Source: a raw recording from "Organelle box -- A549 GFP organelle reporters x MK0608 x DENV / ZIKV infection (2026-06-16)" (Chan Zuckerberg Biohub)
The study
Live A549 human lung adenocarcinoma cells carry one GFP organelle marker and one mCherry virus reporter per well. Wells combine MK-0608, a chemical inhibitor of viral genome replication, or its solvent DMSO with infection or no infection.

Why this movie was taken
It is one of 16 fields from well D3 (dengue virus plus 30 µM MK-0608), to be compared with dengue plus DMSO (C3), uninfected plus MK-0608 (B3) and uninfected plus DMSO (A3). Nobody chose it for what it shows. Top left: GFP-G3BP1, a stress granule marker (maximum projection, which may not span the whole cell depth). Top right: label-free phase, one plane. Bottom left: mCherry pAL40, a dengue infection sensor; from general knowledge, such sensors sit on the endoplasmic reticulum and move into the nucleus once cut by the viral protease. Bottom right: merge, GFP green, mCherry magenta. Spinning-disk confocal, 0.353 µm per pixel; 4 frames, at 0, 6, 12 and 18 h after filming began, a few hours after virus was added; dose not given. Cells can move, divide or detach unseen between frames. Fixed contrast, gamma 0.7; brightest parts may saturate. No bleaching, drift or focus correction.

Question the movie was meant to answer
With dengue virus and MK-0608 both present, do the distributions of the infection sensor and G3BP1, or the cells' appearance, change over 18 h, and in which cells?

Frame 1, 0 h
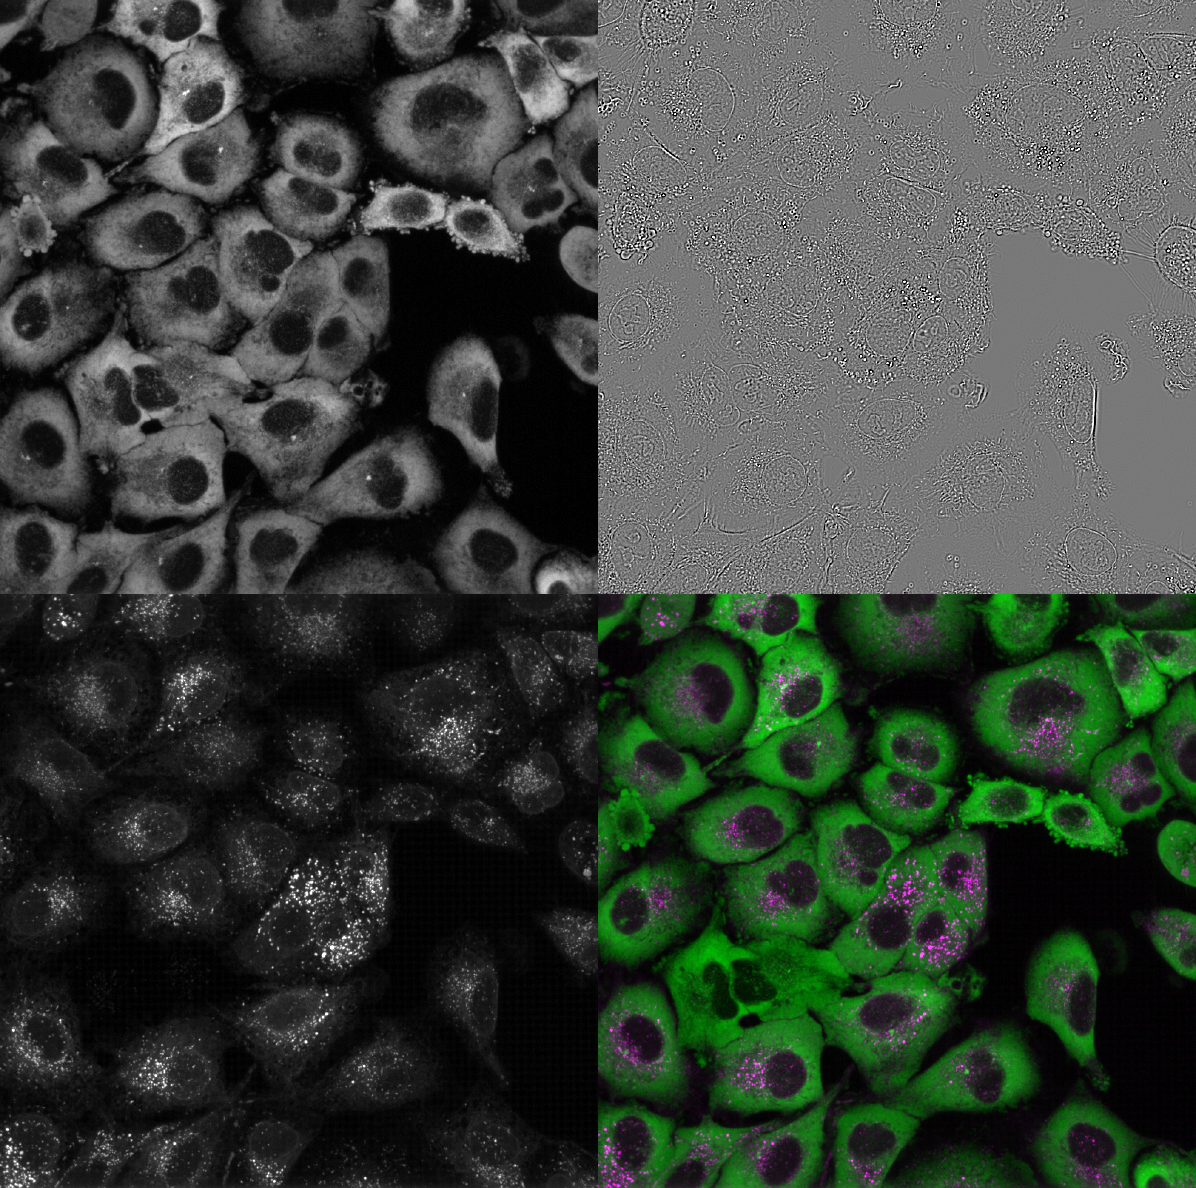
These A549 lung carcinoma cells carry two reporters of dengue infection. G3BP1 is an RNA-binding protein that is normally dispersed through the cytoplasm; when stress stalls translation, it condenses with untranslated mRNA into stress granules. The pAL40 sensor should sit on the ER, where dengue makes its polyprotein and replicates its RNA, and should release mCherry to the nucleus once the viral protease cuts it. MK-0608, a nucleoside analogue, blocks the viral polymerase, so the test is whether cells exposed to virus still build up enough protease to switch the sensor.

At this point the cells show no clear sign of productive infection. G3BP1 is smooth in the cytoplasm and largely excluded from interphase nuclei; the lone bright dots beside some nuclei are too few to suggest a stress granule response. Two rounded cells, at the upper edge and across the gap, show G3BP1 throughout and no nucleus, so they are probably in mitosis. No nucleus clearly outshines its cytoplasm in the sensor channel. Much of the sensor lies in perinuclear puncta, coarsest in a tight cluster of cells beside the gap, over a faint haze and nuclear rims. Uninfected wells show the same puncta, so they are not cleavage; they are probably lysosomes, where mCherry stays fluorescent (PMC3931630), or aggregates. A binucleate cell has almost no sensor, so it cannot report. Most cells are spread, many with lobed nuclei, but a few are small, G3BP1-bright and blebbed, perhaps stressed or dying; the cause is unknown.

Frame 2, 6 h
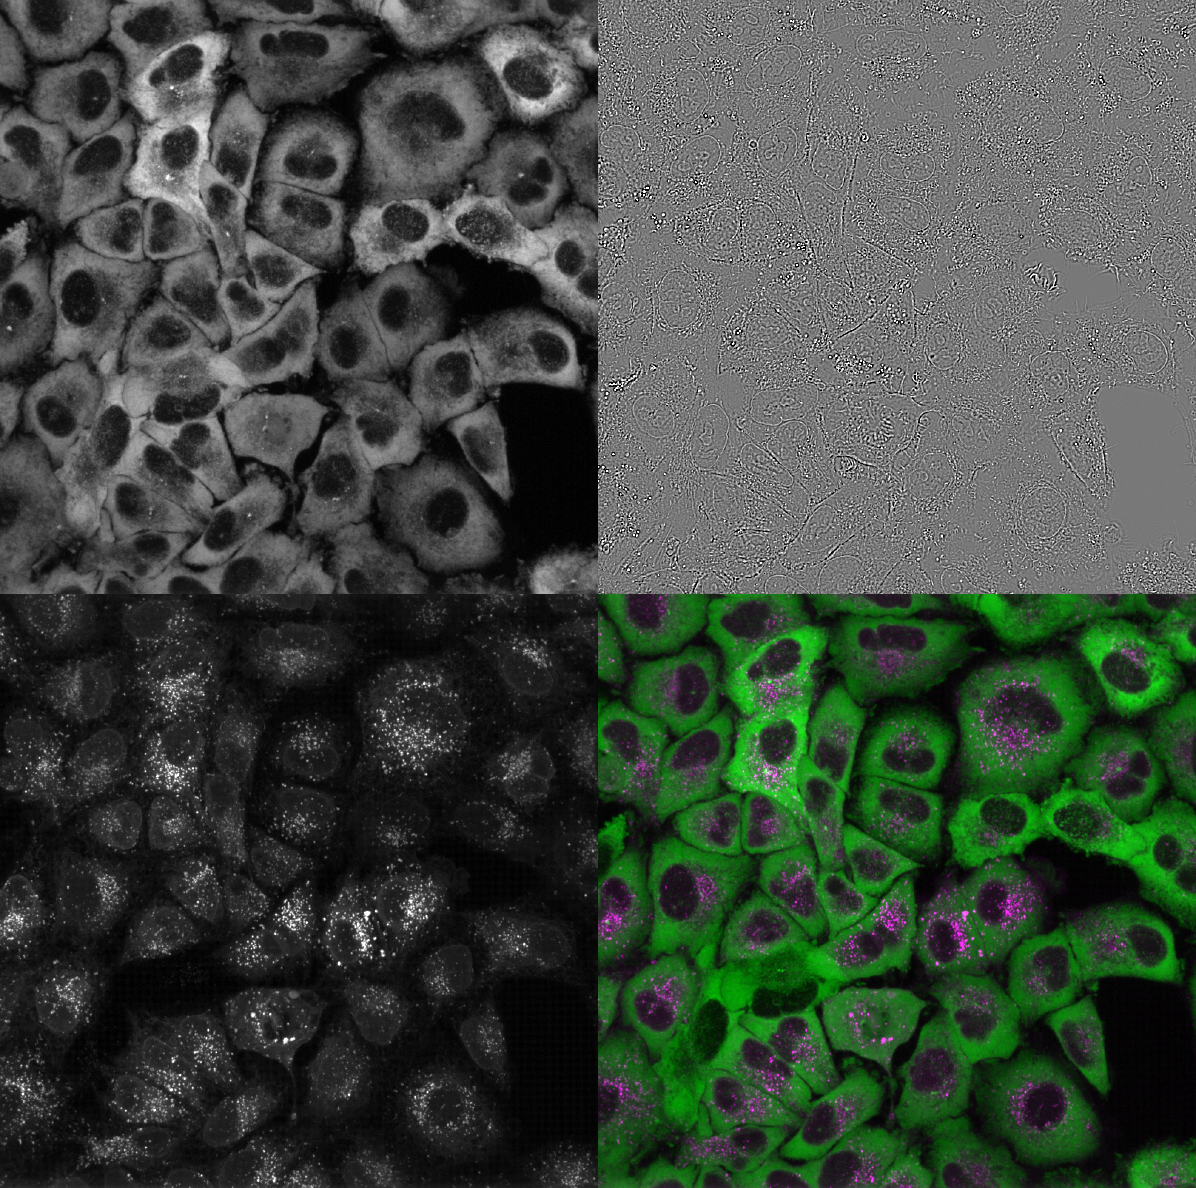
The cells have kept growing and migrating, with no clear sign that virus has taken hold. The layer is denser, and cells now occupy much of the former gap, among them some that probably belonged to the coarse-punctate cluster and have spread apart with their puncta. Side-by-side pairs of small cells suggest recent divisions, though immigration could also add cells.

One cell below that cluster has G3BP1 throughout, with no dark nucleus, and sensor puncta around a small dark centre. It is probably in mitosis: once the nuclear envelope opens, cytoplasmic proteins enter without any protease.

Elsewhere the sensor remains punctate and no interphase nucleus clearly outshines its cytoplasm, while G3BP1 stays smooth. The cells look like uninfected ones given the drug. In a dengue field without drug, about half the nuclei have already filled by this time, so infection alone would have had time to show; the delay fits replication held back by MK-0608, though fewer infected cells here would look the same. The two blebbed cells beside the gap have probably flattened and lost many blebs, which weakens my earlier suggestion that they were dying. The sensor-poor nuclei now lie farther apart; I cannot tell whether they share one cell.

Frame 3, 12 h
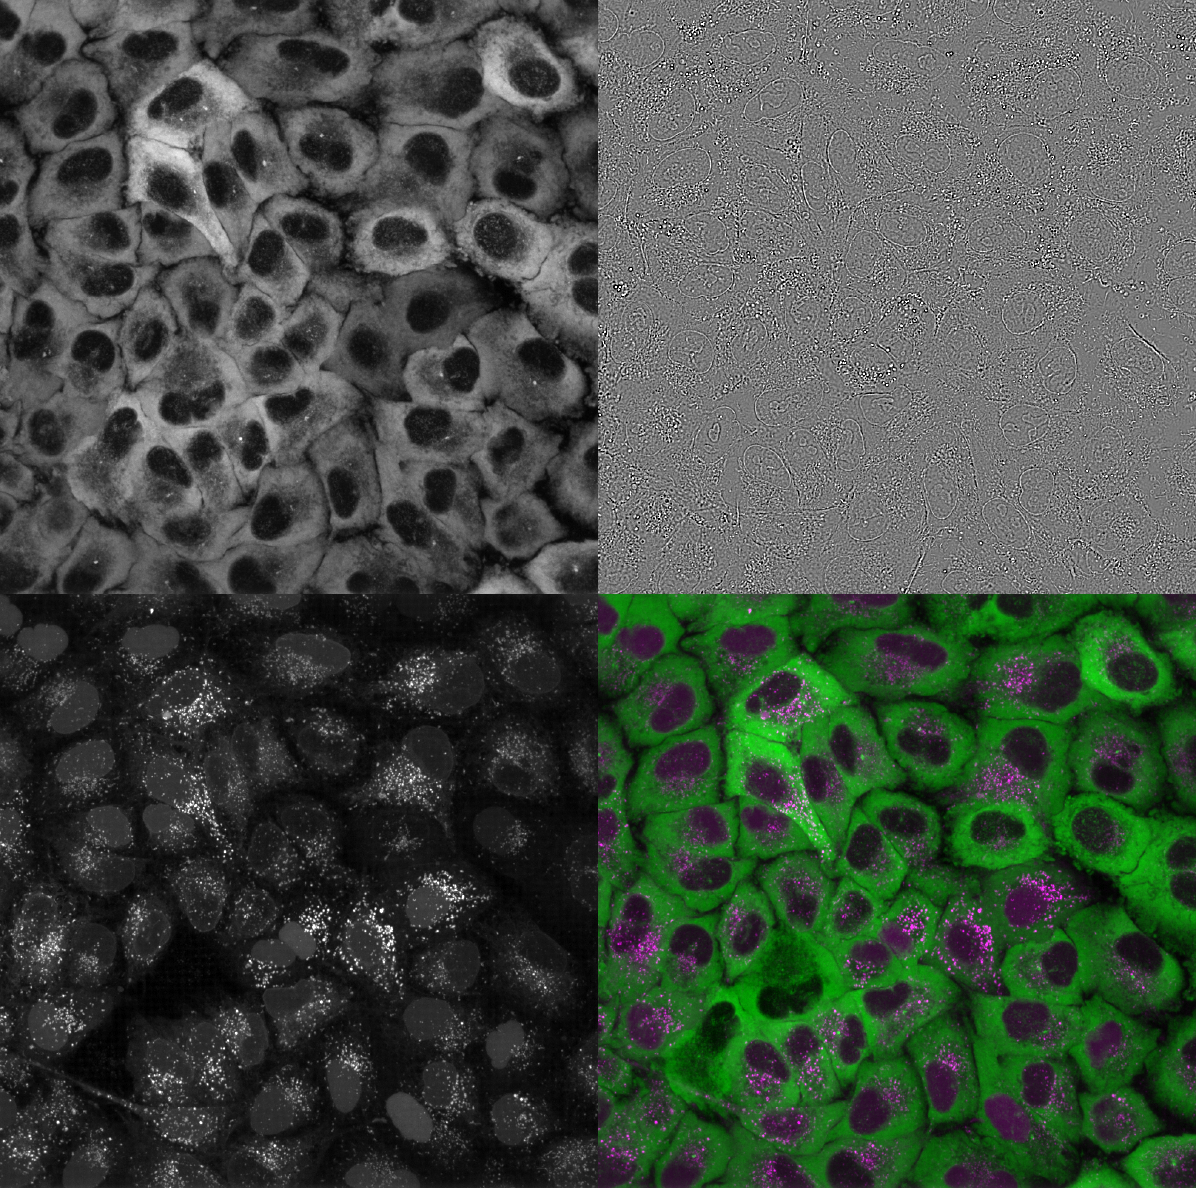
The infection sensor has begun to relocate. In many cells mCherry now fills the interphase nucleus evenly, outshining the surrounding haze, as expected if dengue protease is cutting the sensor. In about two fifths of the larger nuclei mCherry is more than twice as bright as in the cytoplasm around them. The response is uneven: one cell near the lower edge has an especially bright nucleus, and one of the two coarse-punctate cells beside the former gap has a clearly filled nucleus, its partner a fainter one. Other nuclei remain dim. The two sensor-poor nuclei stay dark and now appear to lie in separate cells, arguing against a general rise in background.

Uninfected cells given the same drug keep their nuclei unfilled at this time, so drug-induced cutting by host proteases is unlikely and the viral protease is the probable cause. MK-0608 blocks RNA synthesis, not translation, so incoming genomes could still yield some protease; incomplete inhibition is another possibility. In a dengue field without drug most larger nuclei have already filled, so these cells lag behind. Puncta persist, as they do in uninfected cells, so they still do not report cutting.

G3BP1 remains smooth, without a stress granule response. The cells have nearly closed the gap and remain spread, so sensor switching is not accompanied by obvious damage. The presumed mitotic cell is no longer recognisable, perhaps having divided.

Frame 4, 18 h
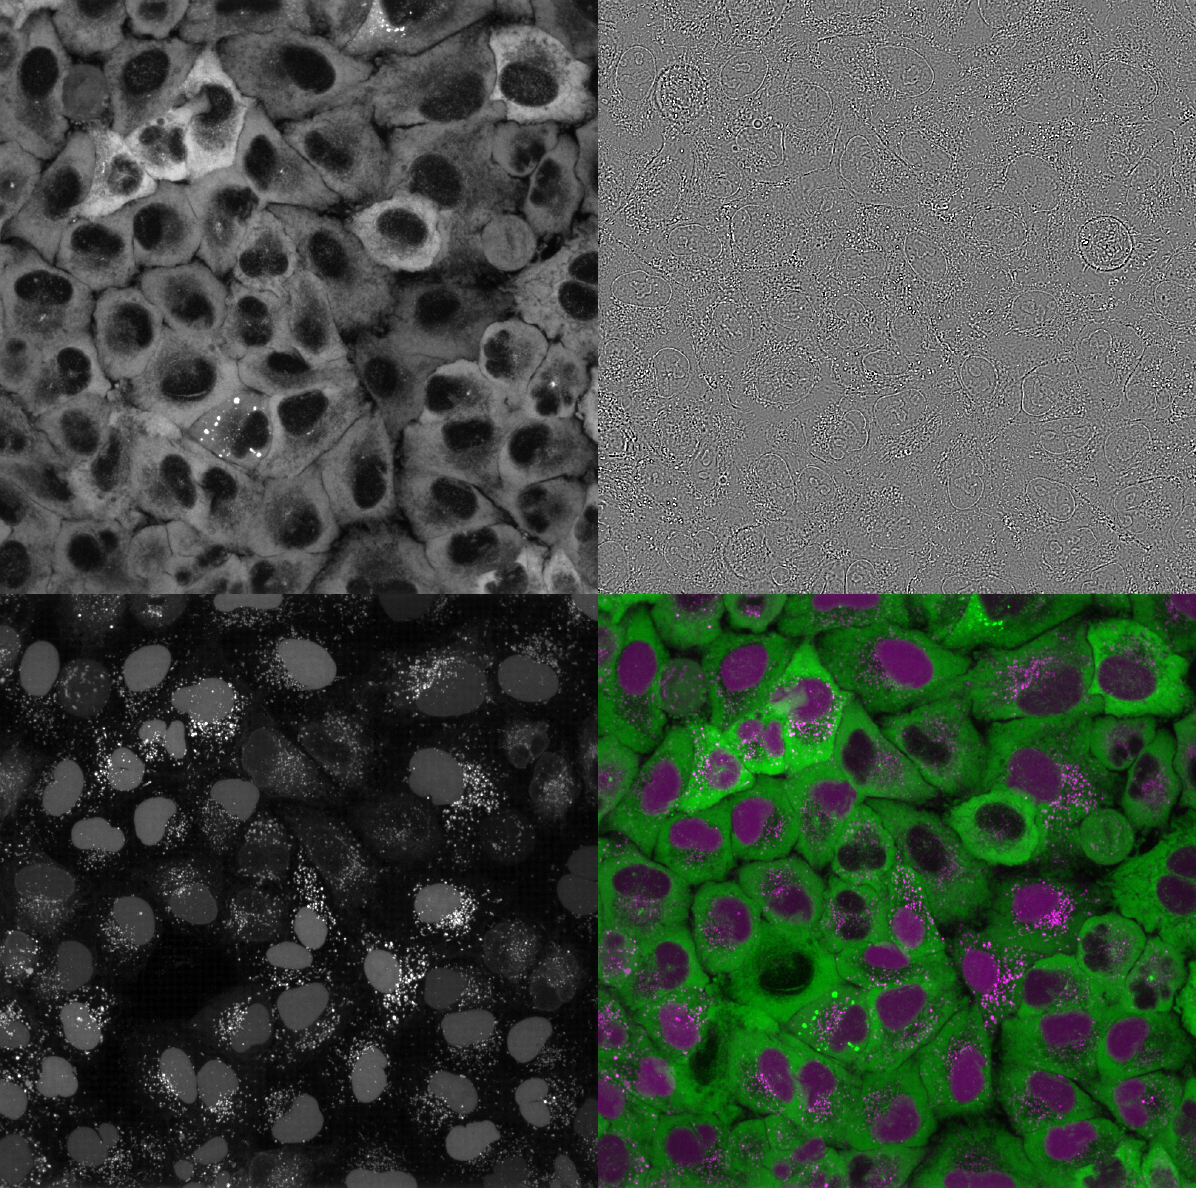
Sensor switching has spread and strengthened: mCherry now fills most interphase nuclei, including both coarse-punctate cells, in about four fifths of the larger ones well above the surrounding haze. The haze in switched cells has thinned, as expected if sensor leaves the ER for the nucleus. Uninfected drug-treated cells show neither change, so dengue protease is the probable cause despite MK-0608. Incomplete inhibition would do this, but so could a little early protease cutting sensor for hours, since nuclear mCherry accumulates. Cells with dim nuclei, several of them neighbours in a patch, keep their haze and nuclear rims: they still hold sensor but have not cut much of it, so infection or protease level probably differs. The two sensor-poor cells stay dark.

G3BP1 has now condensed into bright cytoplasmic granules in two cells, one central and one at the upper edge, probably stress granules. Neither has an especially bright sensor nucleus, so condensation does not track switching. Sensing of viral RNA is plausible, because such cells are more numerous in an undrugged dengue field and absent from the uninfected fields at this time, but unrelated stress remains possible; most switched cells keep G3BP1 smooth.

Two rounded cells have G3BP1 throughout, one with a faint central band like a metaphase plate, so they are probably in mitosis. The layer remains intact, without widespread cell damage.

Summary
The pAL40 sensor should be held on the ER until dengue protease frees mCherry to enter the nucleus. MK-0608 blocks viral RNA synthesis but not translation of incoming genomes, so it need not abolish protease. G3BP1 is diffuse in the cytoplasm until stalled translation gathers it with mRNA into stress granules.

At 0 and 6 h, the sensor lay in perinuclear puncta, haze and nuclear rims, with no clearly switched interphase nucleus. By 12 h many nuclei had filled unevenly with mCherry, and by 18 h most had, more strongly, while the haze in switched cells thinned. This fits continuing cleavage, or slow accumulation from a little early protease. Two sensor-poor cells stayed dark, arguing against rising background.

G3BP1 stayed smooth until 18 h, when two cells held bright granules. Meanwhile the layer thickened and nearly closed its gap by 12 h, and probable mitotic cells were present at 0, 6 and 18 h, so growth continued without widespread damage.

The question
Largely answered for the sensor. Among the larger nuclei measured, those more than twice as bright as their cytoplasm were 0 of 17, 2 of 33, 14 of 36 and 29 of 36 at 0, 6, 12 and 18 h. The few at 6 h match uninfected cells. Two uninfected fields with the drug stayed at 0 to 2 nuclei per frame, and an uninfected field with DMSO did the same, so neither drug nor time alone fills nuclei; dengue protease is the probable cause. A second field of this well behaved like this one. A dengue field with DMSO reached 9 of 17 at 6 h, 16 of 20 at 12 h and 17 of 17 at 18 h. Thus with MK-0608 switching came roughly 6 h later but was not prevented. In other cells a comparable sensor began to move about 8 h after dengue infection without drug (PMC9640912).

G3BP1 changes in only two cells, at 18 h, and neither has an especially bright sensor nucleus; the undrugged dengue field has at least six such cells. Cells become more crowded, but show no widespread rounding or loss. One well per condition and one undrugged dengue field cannot give the drug's effect a reliable size, and the sensor reports protease, not viral RNA or new virus.

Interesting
First, most cells switched late despite a polymerase inhibitor. In other cells MK-0608 inhibits flaviviruses with half-maximal doses of about 5 to 15 µM (PMC4862633), below the 30 µM used here. Protease from incoming genomes could slowly accumulate nuclear mCherry, or replication could be only slowed. I am fairly confident of the delay, not of its cause. Measuring viral RNA per cell, adding a translation or protease inhibitor, and repeating with several drug doses would separate these.

Second, G3BP1 condensed in only two of dozens of cells. Other work finds stress granules largely suppressed in dengue-infected cells (PMC6613768), so these may be rare cells in which viral RNA sensing overcomes that block; their greater number without drug and absence from the uninfected fields at 18 h fit. I am fairly sure these are granules, less sure they are stress granules. Staining for TIA1, poly(A) RNA and double-stranded RNA, and testing whether cycloheximide dissolves them, would help.

Third, at 18 h several cells with dim nuclei sit together beside filled neighbours. They include large smooth nuclei as well as small lobed ones, and they keep sensor haze and rims, so dilution of sensor by division is an unlikely explanation. They may be a related family or a patch that escaped infection or made little protease. The grouping rests on few cells and a second field did not repeat it, so confidence is low. Filming every 10 minutes with lineage tracking, then staining for NS3, would test this.

Fourth, coarse sensor puncta persist in the same probable cells while their nuclei fill, and similar puncta occur in uninfected wells, so they are a pool independent of virus and apparently separate from the cleavable sensor. Lysosomal mCherry is likely, since mCherry stays fluorescent there (PMC3931630). LAMP1 staining and a protease-resistant sensor would test this.

